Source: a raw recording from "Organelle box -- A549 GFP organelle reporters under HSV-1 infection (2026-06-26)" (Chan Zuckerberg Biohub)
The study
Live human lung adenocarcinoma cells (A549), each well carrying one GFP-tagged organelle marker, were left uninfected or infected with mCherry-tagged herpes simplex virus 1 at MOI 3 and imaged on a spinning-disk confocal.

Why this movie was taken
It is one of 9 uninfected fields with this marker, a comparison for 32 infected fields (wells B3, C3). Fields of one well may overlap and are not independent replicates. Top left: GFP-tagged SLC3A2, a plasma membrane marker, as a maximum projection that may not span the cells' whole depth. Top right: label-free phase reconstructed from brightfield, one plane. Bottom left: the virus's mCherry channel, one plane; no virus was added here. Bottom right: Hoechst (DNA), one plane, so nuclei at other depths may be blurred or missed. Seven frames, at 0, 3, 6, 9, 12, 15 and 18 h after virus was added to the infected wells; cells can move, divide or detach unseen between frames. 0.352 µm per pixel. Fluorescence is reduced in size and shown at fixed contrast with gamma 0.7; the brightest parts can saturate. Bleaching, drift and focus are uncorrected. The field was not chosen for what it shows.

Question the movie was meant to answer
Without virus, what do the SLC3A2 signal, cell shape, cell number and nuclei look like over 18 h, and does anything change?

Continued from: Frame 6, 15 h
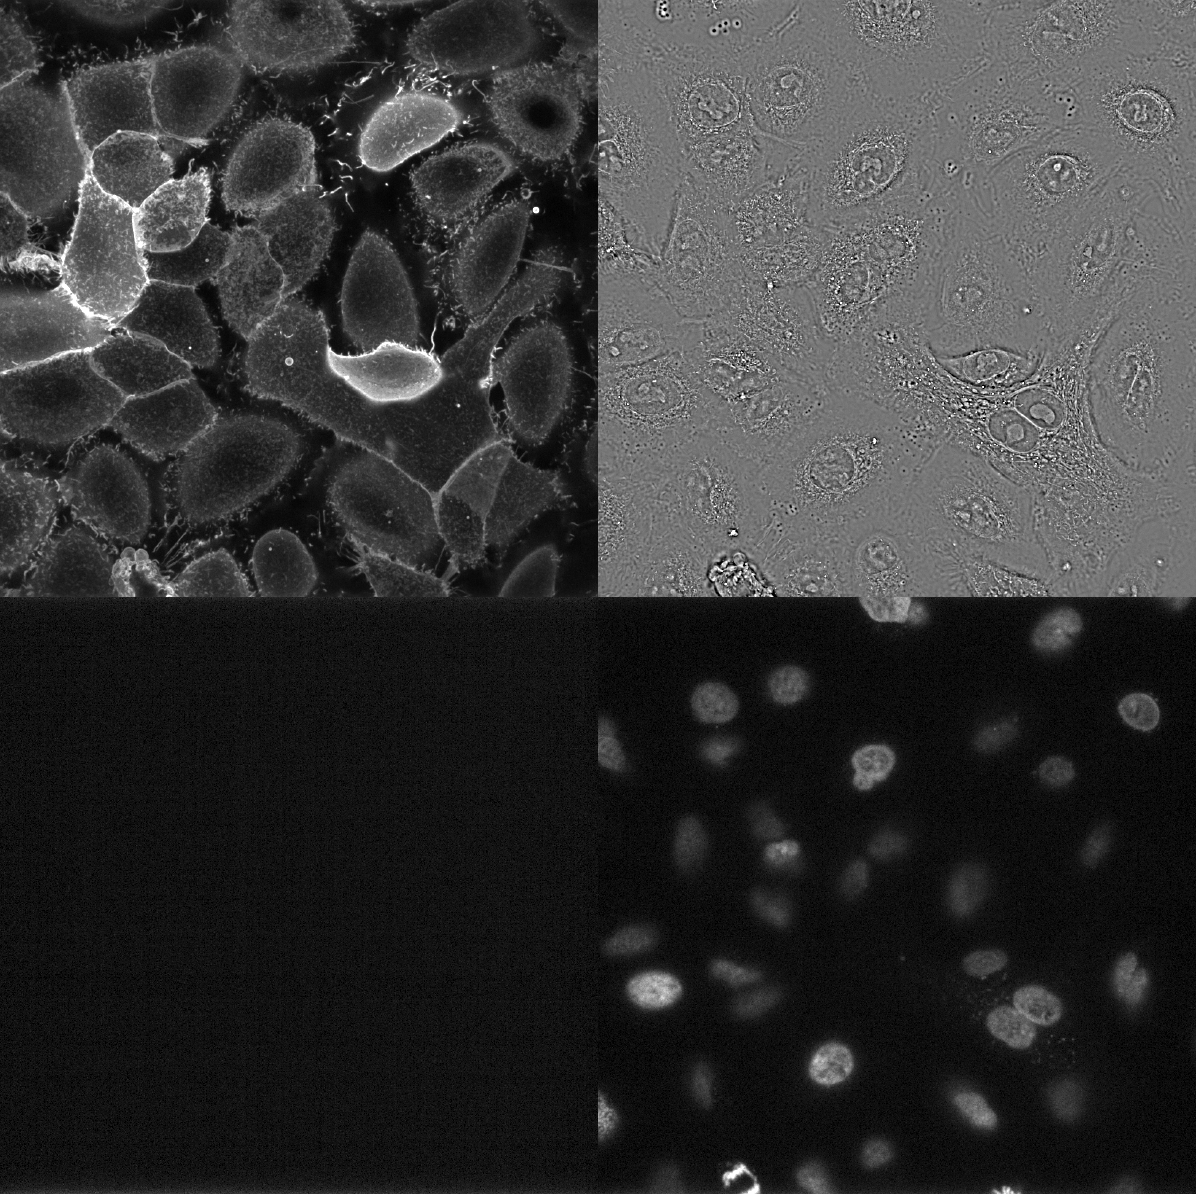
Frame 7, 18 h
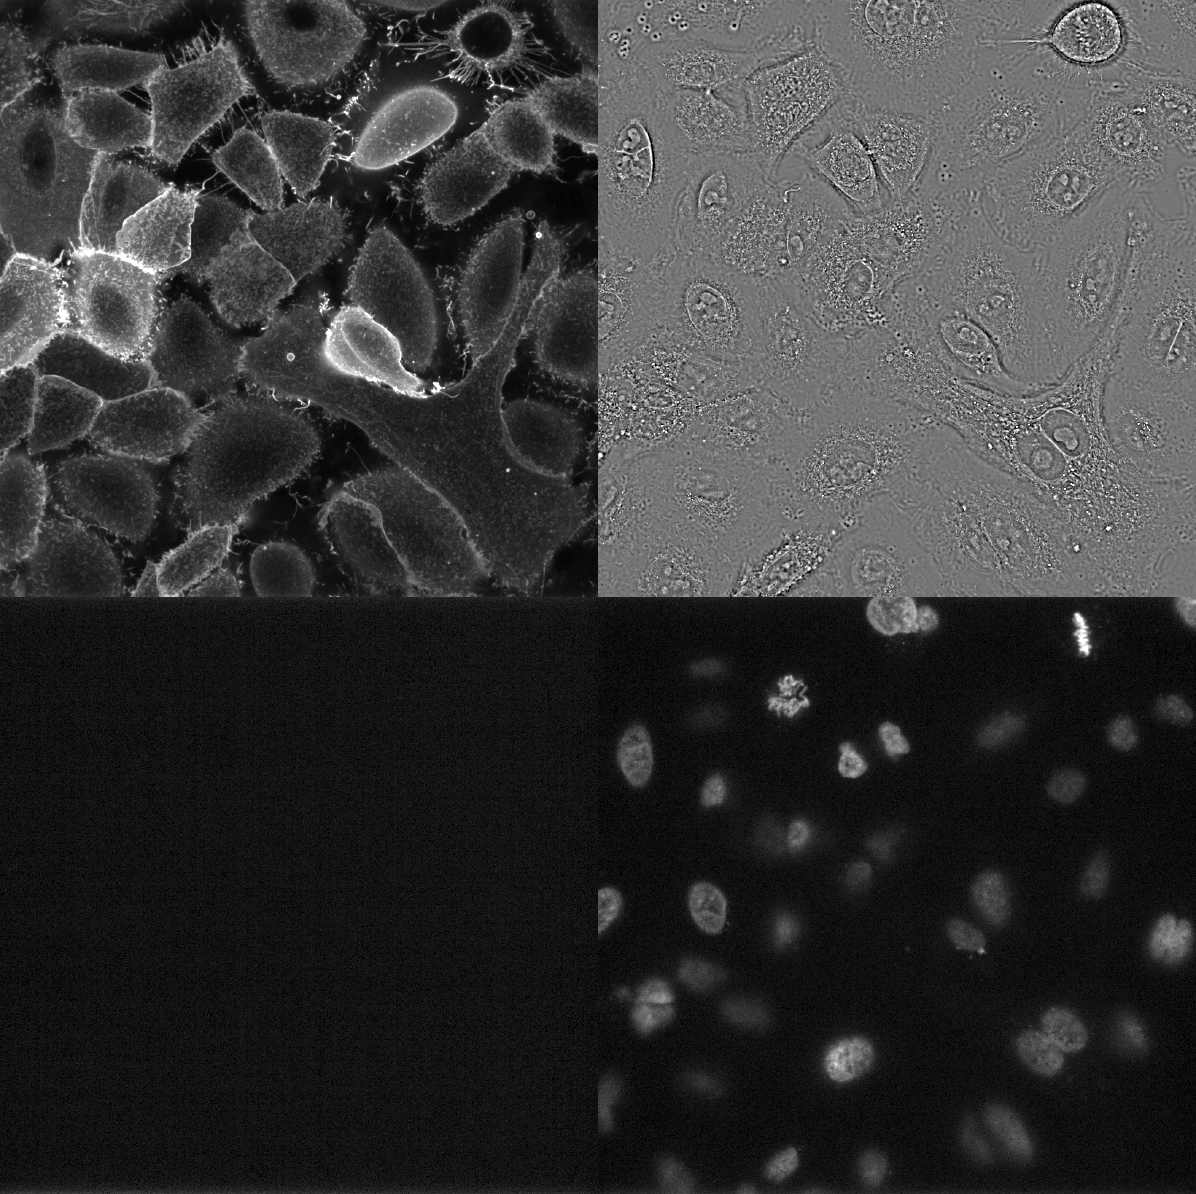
Without virus, these cells are still cycling at 18 h. Near the top edge a cell is in metaphase: it has rounded, with an edge-on chromosome plate and SLC3A2-positive retraction fibres, which in other cells guide daughters as they respread (PMC7614879). Another has condensed, thread-like chromosomes in a still-spread body, so it is probably in late prophase or prometaphase.

The cell with the lobed nucleus has very probably divided: two seamed cells with compact nuclei of about 110 µm² replace it, so that odd shape did not block division. Two similar small-cell pairs, one beside the prometaphase cell and one below the metaphase cell, suggest further unseen divisions. At the lower edge, a narrow, spread cell with a compact nucleus now lies where the rounded one was. It is probably a daughter, which makes apoptosis less likely, though neighbours have shifted too.

Next to the pair born lower down by 15 h, a cell has shrunk behind a new seam, and its nucleus, smooth and single at 15 h, is split by a deep cleft. Two nuclei after an unseen mitosis or one folded nucleus would both fit.

The crescent-shaped bright cell has become tapered again, while the binucleate cell has spread without dividing. SLC3A2 stays at the surface, still unequal between cells, and mCherry stays at background. Over 18 h, rounding, bright condensed DNA and crowding therefore arise from ordinary growth and motility, and would not by themselves indicate infection.

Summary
These uninfected A549 cells crawl, make and break contacts, and proliferate while SLC3A2 stays at their surfaces. At 0 h they were clustered, with about a quarter of the field bare in phase. Lamellae cut this to roughly 15% at 3 h and 5% at 6 h, closed the last large opening by 9 h, and by 18 h the field was crowded with smaller, seamed cells. Division contributed: a likely daughter pair appeared by 6 h and another by 9 h, two by 12 h, and at least three divisions finished by 15 h. Mitosis itself was seen as metaphase at 9 h, late anaphase or telophase at 12 h, probable mitosis at 15 h, and metaphase plus late prophase or prometaphase at 18 h. Metaphase cells rounded but kept SLC3A2-positive retraction fibres, and later small pairs suggest that daughters respread. Motility reshaped cells too: the smooth bright teardrop became compact, tapered again, bent into a crescent against the binucleate cell by 15 h and tapered once more. That large cell kept its paired nuclei throughout. In other work, SLC3A2 supports amino acid uptake and integrin signalling (PMC10562705); this movie shows the marker's location, not those functions.

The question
Partly. SLC3A2 remains a surface and seam marker at every time point, with large cell-to-cell differences. The brightest pair dimmed as they flattened, which could be thinning, dilution or bleaching. Cell shape changes continually, including reversible tapering (0, 6, 9 and 18 h) and mitotic rounding (9 and 18 h). Visible nuclear profiles rise from roughly 25 to 40, but entry, exit and focus also affect that count, so it is not a growth rate. Most nuclei stay in interphase; condensed DNA is clearest at 9, 12, 15 and 18 h. mCherry stays at background, and I saw no clear death. A second field of this well also filled its open space and gained nuclei. One infected field instead lost spread cell area from 6 h, and by 9 h showed clear mCherry and rim-like Hoechst; so sustained retraction with ring-shaped interphase nuclei separates them better than rounding alone. Three-hour gaps, one plane for nuclei and uncorrected bleaching prevent most lineages, death rates or SLC3A2 quantification. Two fields of one well cannot represent all the controls.

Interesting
1. The binucleate cell spread but did not divide for 18 h while neighbours did. It could be an arrested tetraploid or senescent cell, or simply have a long cycle. Binucleation is very likely; arrest is a guess. Longer imaging with a FUCCI reporter, then p21 and EdU staining, would test it. Hoechst-positive specks around its nuclei, clear at most times from 0 to 15 h, could be mitochondrial DNA, dye in vesicles or contamination; mitochondrial and lysosomal markers and a mycoplasma test would separate these.

2. One nucleus was bilobed at 3 and 6 h, three-lobed at 9 h and budded at 12 and 15 h, and two compact nuclei replaced it by 18 h. Weak lamina or an earlier segregation error could explain the lobes. Division is very probable, but its fidelity is unknown. Lamin and H2B reporters with frequent z-stacks would show it.

3. The upper bright cell left SLC3A2-positive threads by 9 h, still present at 15 h. Retraction fibres are likely; migrasomes are speculative. TSPAN4 labelling and electron microscopy could distinguish them.

